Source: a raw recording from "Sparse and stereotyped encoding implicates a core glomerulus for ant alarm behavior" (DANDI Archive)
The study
The authors image odour-evoked calcium signals in the antennal lobe, the brain's first smell centre, of living clonal raider ants (Ooceraea biroi). They ask how alarm pheromones are represented across its glomeruli and how alike this is between individuals.

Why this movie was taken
It is one of many recordings, each with one odour (alarm pheromone, general odorant or paraffin oil control), made to compare odours and ants. Here a 55-day-old worker gets the general odorant ethanol (48%) from 2.3 to 7.3 s. GCaMP6s in olfactory sensory neurons brightens as calcium rises. Right antennal lobe; up is lateral, right anterior, though the picture may be rotated or mirrored. Left panel: fluorescence, dim planes brightened. Right panel: rise over the first two volumes, black 0% or less to white +150%; falls are not shown. Two-photon, 40 volumes about 1.2 s apart, 0 to 47.18 s; 0.385 µm per pixel, each panel about 148 µm wide. Maximum projection of 8 of 33 planes (35-140 µm deep, 15 µm apart), so depth is lost and skipped planes are unseen. Sideways shifts were corrected; depth drift and bleaching were not, and movement can cause speckle, patches or bright edges at right.

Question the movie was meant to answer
Does fluorescence in the antennal lobe change around the ethanol stimulus, and if so where and when?

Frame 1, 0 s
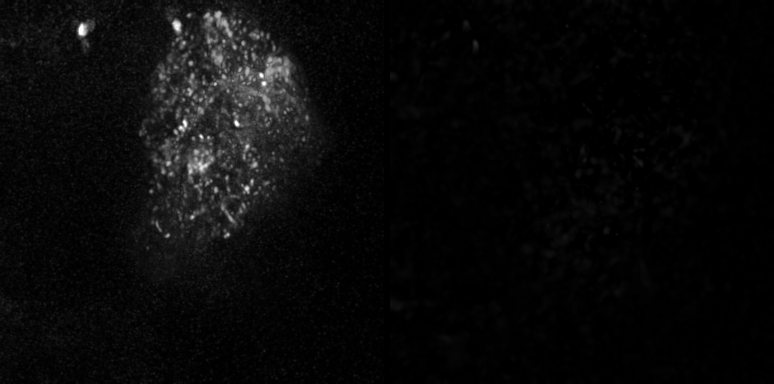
The antennal lobe is the ant's first smell centre, where olfactory sensory neurons from the antenna end in glomeruli. In insects generally, neurons expressing the same odorant receptor tend to converge on the same glomerulus, so an odour is read out as a combination of active glomeruli; ants have several hundred. When odorant opens receptor channels on the antenna, spikes travel down the axons and calcium enters the terminals. GCaMP6s here is in those sensory neurons, so it reports the input to the lobe, not the projection neurons or local interneurons that process it.

Before ethanol arrives at 2.3 s, the axons show only resting GCaMP6s fluorescence. It fills an oval lobe with fine puncta and short fibre segments, probably axon varicosities and bundles, with a few denser patches that may be glomeruli; stacked depths blur their borders. The few very bright spots could be GCaMP-rich swellings or autofluorescent granules, so brightness alone does not mean activity. The rise map is almost empty, as it must be when this volume helps set the baseline, so quiet input is not proven. The test is whether ethanol, a general odorant at high concentration, recruits a few glomeruli or many, and how long their calcium stays raised.

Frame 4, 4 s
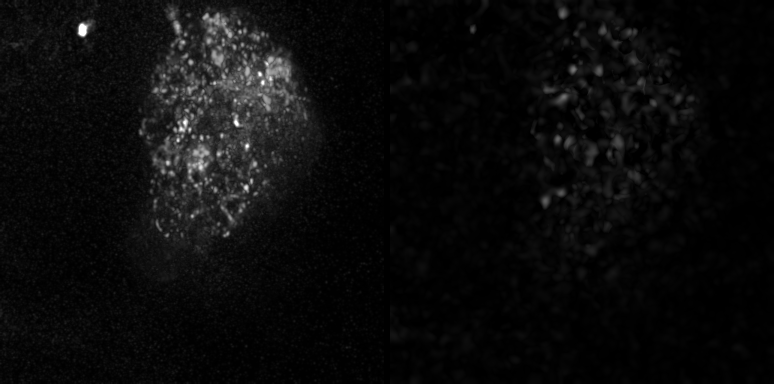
About 1.3 s into the ethanol pulse, the sensory axons show no convincing glomerular response yet. The rise map has gained many weak, scattered spots across most of the lobe, a few microns wide and mostly well below its ceiling. Some calcium may be entering scattered terminals, since ethanol at this strength could weakly drive many receptor types.

Tissue movement explains much of the pattern at least as well. The spots are fine, some are crescents or paired edges, and they began in the volume around odour onset. The compact body at the lobe's lateral edge has also faded by nearly half while a dimmer extension beside it has brightened, as if the planes now cut it at another depth. That change was already under way at 1.2 s, before ethanol arrived, so the odour cannot have started it. The denser patches that may be glomeruli do not clearly brighten as units. Real input should fill coherent patches and hold or grow while ethanol stays on, until 7.3 s.

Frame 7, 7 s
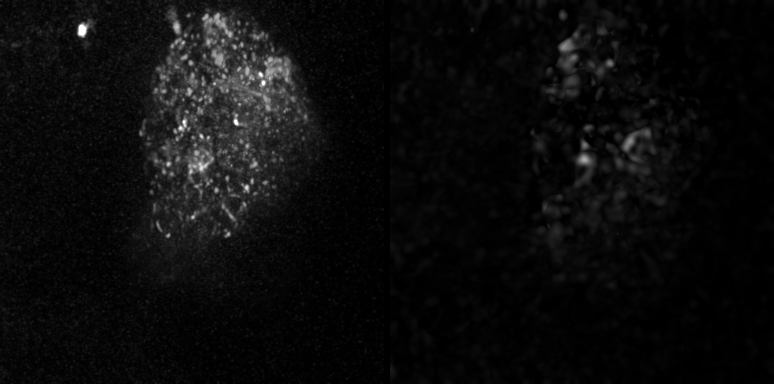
Late in the ethanol pulse, one group of sensory axon terminals is probably taking up calcium: a chain along the posterolateral margin. Across a patch about 11 µm wide, its fluorescence has climbed steadily, by about 7% at 4 s, 19% at 5 s, 31% at 6 s and 34% at 7 s, with the brightest spot staying in one place. Depth shift is a weak explanation here, because at 7 s the rest of the lobe matches its resting outline better than at 4-6 s. In a second ethanol recording from the same ant, the matching place rises over the same seconds by nearly as much. This would be sparse input from one or a few receptor types rather than lobe-wide recruitment, although an odour-triggered body movement repeated in both trials is not excluded.

The mid-lobe patches are less convincing. A compact spot with a tail, over a denser patch that may be a glomerulus, and a broken ring about 12 µm across just anterior to it both appear only at 7 s. The projected fluorescence does not rise with either of them, so varicosities moving within single planes could produce both.

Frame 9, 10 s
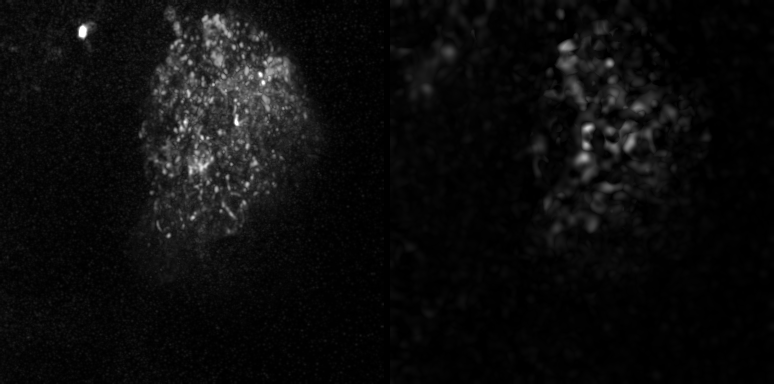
Over 2 s after ethanol ends, calcium in the posterolateral chain of sensory axon terminals shows no clear decay. Its fluorescence peaks near 36% above rest at 8 s and is still about 30% up at 10 s, with its brightest part unmoved. It remains the best candidate for sparse input from a few receptor types, and slow GCaMP6s decay or lingering odour could explain signal outlasting the pulse. In the second ethanol recording from this ant, the same place also peaks at 8 s.

The rest fits glomerular input poorly. By 10 s many new small spots have appeared in mid-lobe and toward its anterior and medial sides, after the stimulus rather than during it. The broken ring has lost its outline, becoming separate blobs. The mid-lobe punctum has grown a tail toward the lateral side, and faint rises appear outside the lobe near the isolated bright body, so the tissue has probably shifted in depth. I would call the chain a probable response, the compact mid-lobe spots possible ones, and the new speckle mostly movement.

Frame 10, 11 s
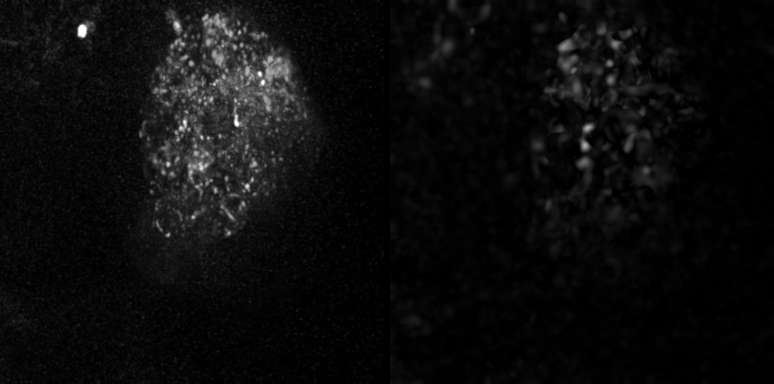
About 4 s after ethanol ends, the posterolateral chain of sensory axon terminals keeps its raised calcium signal, about a third above resting fluorescence. The second ethanol recording from this ant has already lost about half of its rise here by this time, so the duration is less repeatable than the onset. Slow clearance or lingering odour could hold the signal up, and a lasting depth shift is not ruled out.

Much of the speckle that appeared in mid-lobe and toward its anterior and medial sides at 10 s has weakened within one volume, and finer fragments have replaced it in the lateral half, including a thin streak across the lobe. Patches that come and go this quickly after the odour support movement over glomerular input. The mid-lobe spots keep their places.

The fluorescence suggests the lobe is moving back toward its resting depth: curved fibres near the medial end regain clear arcs about 10 µm across, much as they looked before the odour, probably axons skirting glomeruli. The chain barely dims during that return, which argues against displacement as its main cause. The rise map shows no matching rings, so these outlines reveal anatomy rather than activity.

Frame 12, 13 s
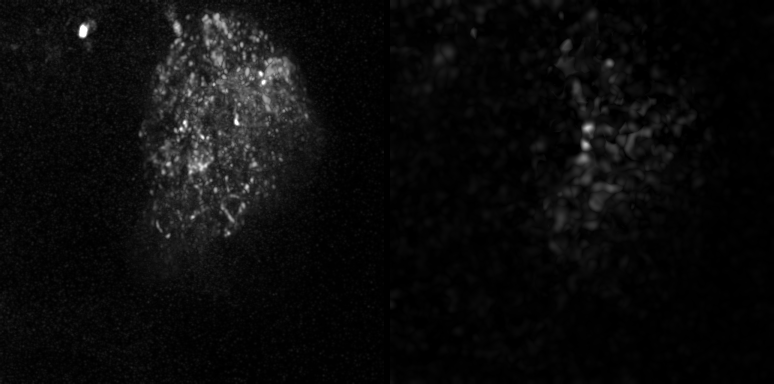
About 5-6 s after ethanol ends, the raised calcium in the posterolateral sensory axon terminals falls by more than half. The chain holds about a third above rest at 12 s, then drops to about 13% by 13 s without vanishing. The second ethanol recording from this ant shows a similar drop about two volumes earlier, so a delayed decay of odour-driven input is plausible. The drop coincides with the lobe settling closer to its resting outline, so a depth shift may have added to it. It cannot easily explain the whole rise, because the chain was just as bright at 7 s, when the anatomy was also close to rest.

The three mid-lobe spots, in a row about 15 µm long, brighten at 12 s and partly fade at 13 s while keeping their places. The two lateral ones also brighten in the projected fluorescence, whereas the most medial one does not. A late rise without odour could be spontaneous activity or movement, and the second ethanol recording shows no rise at the matching place.

Meanwhile, weak broader patches appear toward the medial side. They arise as fibres there regain their resting outline, and they show no sustained shape, so they are not evidence of a delayed glomerular response.

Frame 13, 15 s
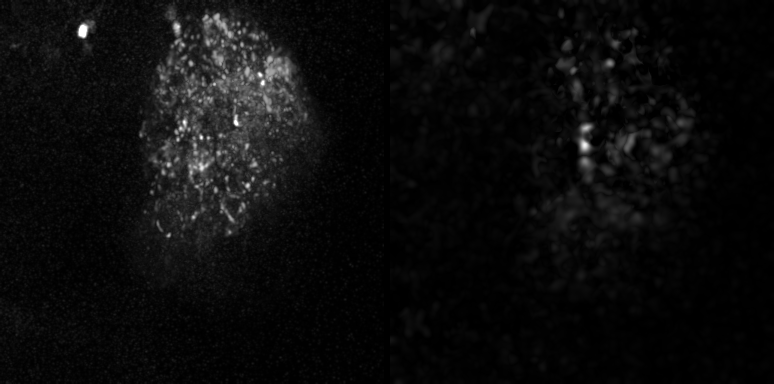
About 7-8 s after ethanol ends, the sensory axon terminals still show no shared calcium decay, and the three mid-lobe spots no longer change together. The middle spot brightens again and becomes the strongest, the most lateral one narrows into a crescent, and the most medial one stays about the same. One glomerulus driven by odour should brighten and fade more evenly across its terminals. Each spot is only about 4-5 µm wide, so varicosities moving in and out of the sampled planes fit better, though spontaneous spiking in a few axons remains possible.

The discrete medial patches seen at 13 s have dissolved into faint haze within one volume, while weak blobs appear near the anterior margin, outside any steady outline. In the fluorescence, the mid-lobe punctum has lengthened into a hook again and the anterolateral side looks hazier. Together these changes favour continuing depth movement over delayed recruitment of new glomeruli.

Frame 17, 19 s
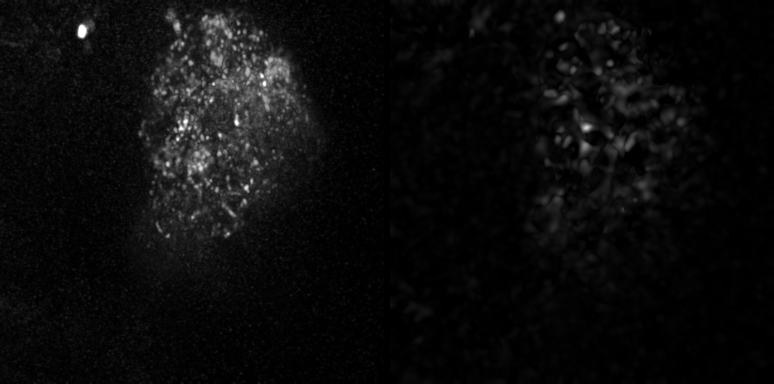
The sensory axon terminals give no sign of a delayed ethanol response 8-12 s after the pulse. The posterolateral chain's remaining rise, still near a fifth at 17 s, falls to about a twentieth by 19 s. The three mid-lobe spots keep their places through 18 s, with the most medial one strengthening at 17 s, then all three dim within one volume at 19 s. Their shared fall weakens my 15 s reading that they behave independently, but it does not make them one glomerulus.

Calcium clearance could lower GCaMP6s signal this quickly. Yet as the spots fade, a web of weak patches and dark gaps appears across much of the lobe, including its anterolateral part. In the fluorescence, the axon anatomy departs abruptly from its resting outline, after lying close to it at 16-18 s, with the medial fibres changing most. Such widespread rearrangement fits a sudden depth shift better than many glomeruli activating without odour. The plateau itself is harder to explain that way, because the two lateral spots stayed bright while the lobe was near its resting outline. Lasting calcium in a few axons therefore remains possible.

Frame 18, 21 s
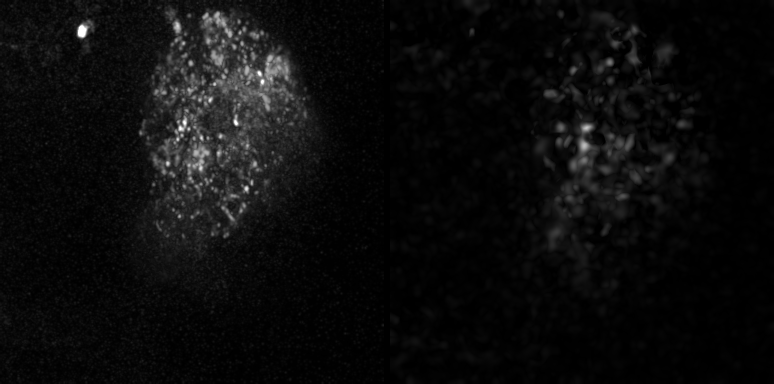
Nearly 14 s after ethanol ends, the sensory axon terminals still show no lobe-wide signal, but the mid-lobe group partly recovers from its dip at 19 s. The middle spot brightens most, the lateral one holds, and the most medial one is now a close pair. They lie along the denser patch that may be a glomerulus, which also looks brighter and more drawn out in the fluorescence, so spontaneous spiking in a few of its axons is possible.

A dip and recovery within about two volumes, long after the odour, fits tissue moving out of and back into the sampled planes at least as well. The broad anterolateral web has broken into fine fragments, the medial fibres have rejoined into a branched outline, and diffuse haze has grown beyond the lobe's posteromedial edge. These changes in anatomy still favour movement, so the recovery is weak evidence for activity and none for an ethanol-timed response.

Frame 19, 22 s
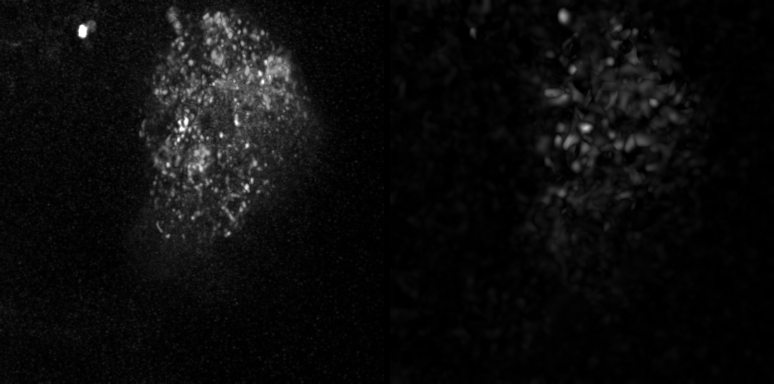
About 15 s after ethanol ends, the sensory axon terminals lose most of the mid-lobe recovery seen at 21 s, and they lose it unevenly. The middle spot breaks into weaker pieces with dark gaps between them, and the most medial pair shrinks to one small spot, yet the lateral spot stays bright. If these were terminals of one active glomerulus, calcium should clear from them more evenly, so this weakens the case for spontaneous spiking there.

The web of weak patches also returns across the anterolateral lobe, much as at 19 s. At the same moment the structure at the lateral edge thickens and shows a compact rise, while its deeper-lying bright part dims. Because the axon anatomy again departs from its resting outline as the web appears, the tissue has probably shifted in depth again. Small local calcium changes could be hidden within this, but nothing here is timed to the odour.

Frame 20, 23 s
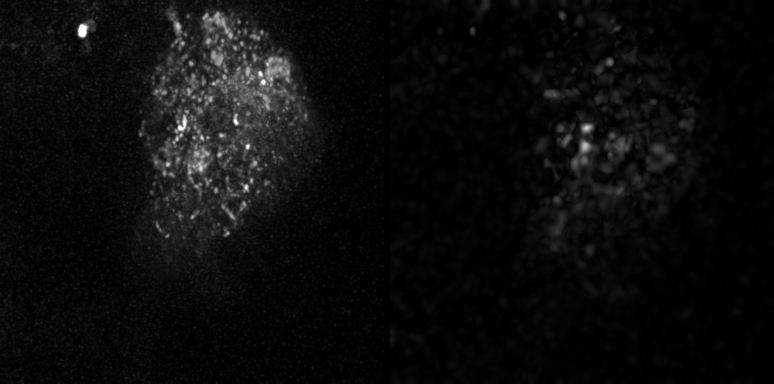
About 16 s after ethanol ends, the mid-lobe axon terminals regain the signal they lost at 22 s. The middle spot is bright and whole again, the most medial one is once more a close pair, and the lateral spot stays bright. Meanwhile the anterolateral web breaks into faint fragments and the compact rise at the lateral edge shrinks.

This repeats the earlier swap: the web is strong when the mid-lobe group is weak (19 and 22 s) and the reverse at 21 and 23 s. The tissue probably moves back and forth between two depths, exposing different varicosities each time. The axon anatomy agrees, moving closer to its resting outline than at 22 s. Spontaneous calcium in a few axons could still add to the stable spots.

A weak, lumpy patch about 13 µm across also appears anteromedially. It is roughly glomerulus-sized, but resting GCaMP6s is dim there, so a small shift could produce it, and it comes too late to be an ordinary ethanol response.

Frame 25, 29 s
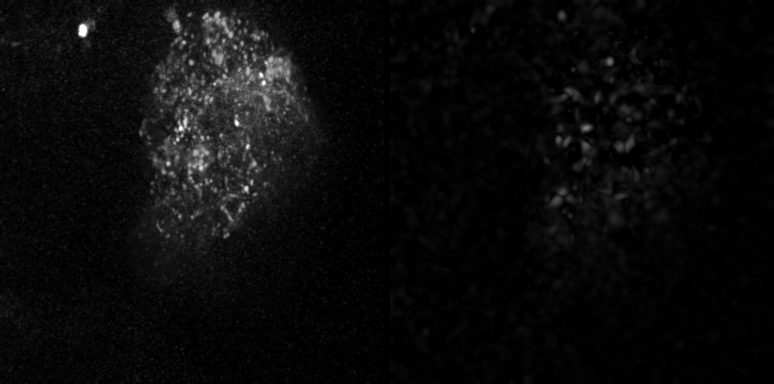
About 16-22 s after ethanol ends, the mid-lobe sensory axon terminals lose much of their remaining raised signal. The group stays bright through 25 s, weakens by 27 s, then by 28 s the middle spot collapses into small fragments, while the lateral spot dims but persists to 29 s. The surrounding axon anatomy changes little between 27 and 28 s, so calcium clearance in a few axons is a fair explanation for this loss. Terminals of one glomerulus should fade more evenly, however, and dark gaps open beside the surviving pieces.

Small movements still leave their mark. Just anterior, a patch sharpens into paired lobes beside a dark gap, and a small clover-like cluster appears medially at 29 s. Such pairings arise when varicosities shift against their baseline positions. The anteromedial patch from 23 s also loses its outline by 24 s, so it was not sustained input.

My two-depth swap was too simple: at 28 and 29 s the anterolateral web stays weak although the mid-lobe group fades. The lobe shows no steady drift or marked bleaching either, because its anatomy is still close to rest at 29 s and its total fluorescence has fallen by only about 3%.

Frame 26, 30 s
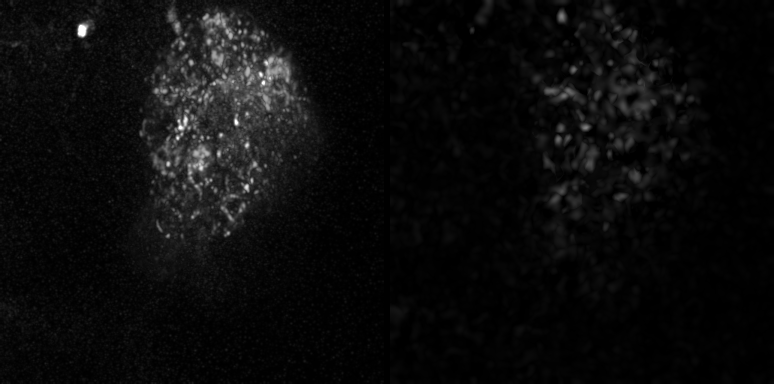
About 23 s after ethanol ends, weak apparent rises return across many sensory axon terminals within one volume, most clearly in the anterolateral lobe. Streaks along the posterolateral margin strengthen too, while the paired lobes anterior to the mid-lobe group dim and the medial clover-like cluster blurs. Gains beside losses, with no odour to time them, fit varicosities shifting through the sampled planes better than many glomeruli being activated.

One anterolateral patch forms a ring about 10 µm across around a small central spot. That is a plausible size for a glomerulus, but it is faint and new, and its dark gaps could equally come from axons displaced against their baseline positions.

The fluorescence supports movement: the structure at the lateral edge lengthens, and a curved outline on the posterior margin becomes clearer. The web strongly resembles the ones at 19 and 22 s, so the lobe probably revisits a similar displaced position rather than drifting steadily away. Spontaneous calcium in a few axons could be hidden within this.

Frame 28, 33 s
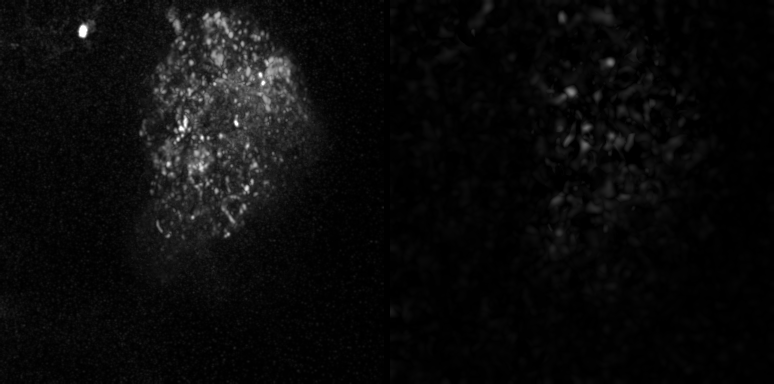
About 24-26 s after ethanol ends, the sensory axon terminals lose the weak, widespread rise seen at 30 s, leaving a few compact spots. The anterolateral ring breaks up by 31 s and is only fragments by 33 s, so it was not sustained glomerular input.

Two spots behave differently. The posterolateral streaks condense into one spot about 5 µm across, which brightens at 31 s and stays. A second, farther lateral, over a denser patch that may be a glomerulus, regains by 33 s the brightness it has mostly held since 7 s, after dipping at 30 s. Its first appearance fell late in the ethanol pulse, but it has never decayed clearly and the second ethanol recording from this ant shows nothing there, so it is poor evidence of an odour response. Spontaneous calcium in a few axons is possible, but each spot is small enough to be a varicosity entering a sampled plane, and neither fills a glomerulus-sized patch.

Movement still explains more: in mid-lobe, patches briefly circle a dark gap at 31 s, then break apart by 33 s, and faint rises near the lateral edge shift too. Meanwhile the axon anatomy returns close to its resting outline by 33 s, which fits the web's disappearance.

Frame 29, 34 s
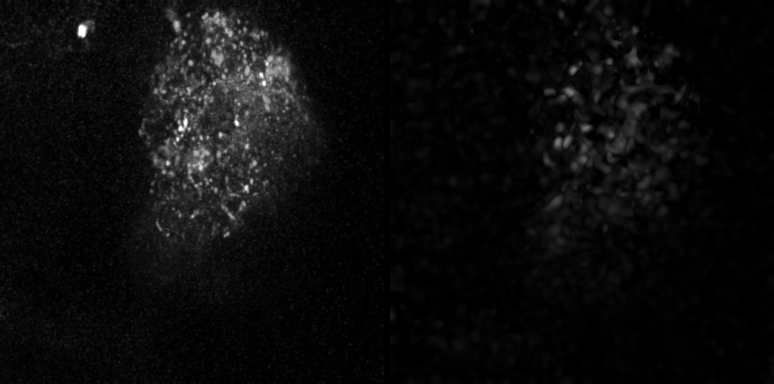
About 27 s after ethanol ends, weak apparent rises spread again across many sensory axon terminals within one volume, now from the anterolateral lobe through mid-lobe toward the medial side. They join into irregular patches and a thin band roughly 20 µm long, without the rounded outlines expected of active glomeruli. The structure at the lateral edge brightens at the same moment, and the pattern resembles the webs at 22 and 30 s. The lobe has therefore probably returned to a similar displaced position, though spontaneous calcium in some axons could be mixed in.

The two spots I singled out at 33 s lose standing. The farther lateral one shrinks and dims, while the posterolateral one weakens, stretches and gains neighbours. Posteriorly in mid-lobe, a streak becomes a close pair of spots, each small enough to be a varicosity entering the planes. None of this looks like a late ethanol response.

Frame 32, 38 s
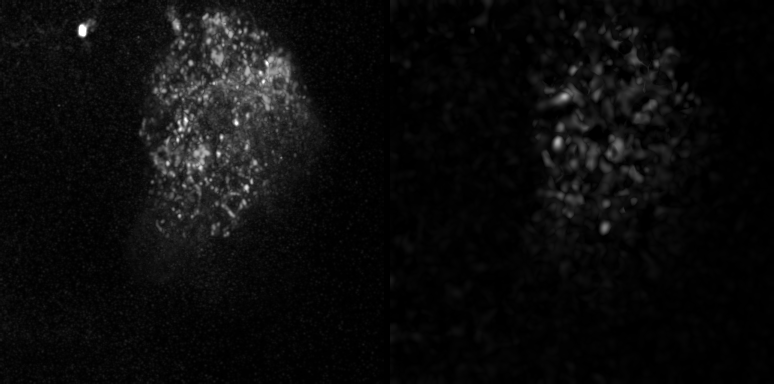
About 28-30 s after ethanol ends, the weak widespread signal across the sensory axon terminals ebbs only modestly by 36 s, then returns in a stronger, coarser form at 38 s. Even compact spots follow the swing: posteriorly in mid-lobe, the close pair nearly vanishes at 36 s and only one member returns, brightly, at 38 s. The posterolateral spot holds, then stretches into a streak about 15 µm long beside a dark gap. At 38 s the lobe's anatomy also departs farther from its resting outline than at any earlier time. One-sided losses and edges like this fit shifting varicosities better than calcium entering whole glomeruli.

One new spot, about 4 µm across at the medial end, appears at 36 s and holds at 38 s. The fluorescence there gains a punctum about 2 µm wide beside an older one. The nearby fibres change outline, so an axon swelling may have entered a sampled plane, though a local calcium rise is also possible. A mid-lobe patch about 9 µm across lasts from 35 s but keeps changing shape. Spontaneous spiking could contribute to either, but neither is timed to the odour.

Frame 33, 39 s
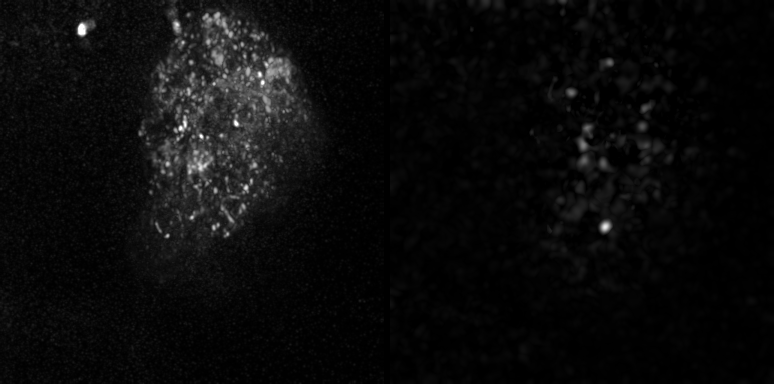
About 32 s after ethanol ends, most sensory axon terminals lose their weak apparent rise within one volume, leaving a few compact spots. The posterolateral streak gives way to a small round spot and the bright spot posteriorly in mid-lobe vanishes, while a row of small spots about 15 µm long appears in mid-lobe, its medial end over a denser patch that may be a glomerulus. The axon anatomy returns almost to its resting outline at the same moment, and the medial fibres sharpen into short strands. The lobe has therefore probably swung back from its 38 s displacement, which explains the widespread loss without any fall in calcium.

The medial spot is the exception, brightening in place for a third volume to nearly three times its resting fluorescence. A swelling carried into view by that displacement should have faded as the lobe swung back. This makes spontaneous calcium in one axon more likely, although the source is varicosity-sized and a locally moved swelling remains possible. It is far too late to be an ordinary ethanol response.

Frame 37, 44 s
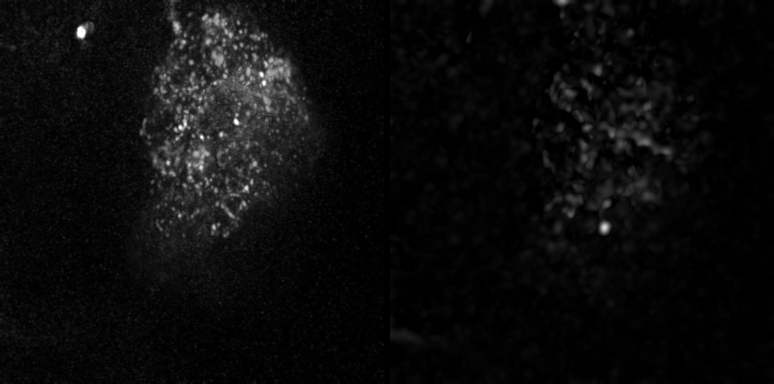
About 33-37 s after ethanol ends, the sensory axon terminals show weak apparent rises that alternate between volumes, then spread widely at 44 s. The mid-lobe row is clear at 39 and 41 s, whereas at 40 and 42 s it gives way to a posterolateral patch and other small spots. The two-depth swap I dropped at 29 s therefore fits this brief stretch, perhaps because rhythmic brain movement is sampled only every 1.2 s.

At 44 s a web fills much of the lobe, including a thin streak about 30 µm long running to the anterior margin. It resembles the earlier webs only weakly, so the displacement probably differs. In the fluorescence, the isolated body outside the lobe shifts and the medial fibres depart from their resting outline. A streak crossing the lobe like this suggests a displaced axon bundle or tissue boundary more than an active glomerulus.

The medial spot stays raised throughout, but it is not steady. It dips somewhat at 40 s and by about a third at 44 s, when the fibres around it are displaced, and it is brightest at 41-42 s, when they match rest. Movement therefore seems to hide part of its light rather than create it, which favours a lasting calcium rise in one axon.

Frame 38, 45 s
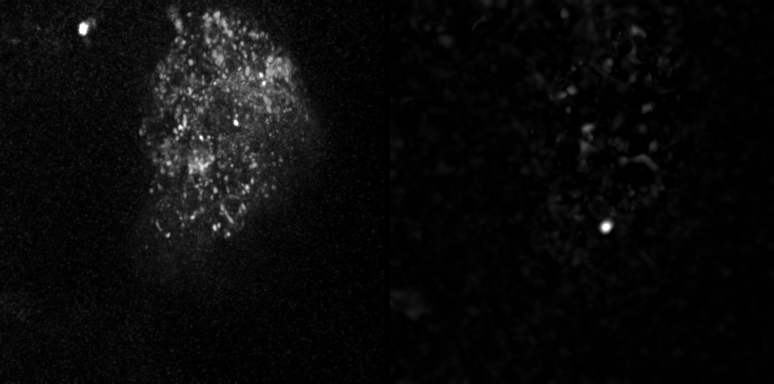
About 38 s after ethanol ends, the sensory axon terminals lose almost all of the web seen at 44 s within one volume, while the medial spot brightens to near the map's ceiling. One lobe-wide calcium change would not easily produce both, so the web was probably another movement episode. The long streak shortens to a curved band about 15 µm long bordering a dark gap. That outline could follow a glomerulus, but a rim with no filled centre fits displaced axons better than active terminals. The isolated body outside the lobe shifts back, and the axon anatomy again lies close to its resting outline.

The medial spot stays round and about 4 µm across, and it recovers as the fibres around it return to place. Calcium lasting in one axon explains this better than a general shift of the lobe. A swelling that moved on its own, independently of its neighbours, would look the same. Neither is timed to ethanol.

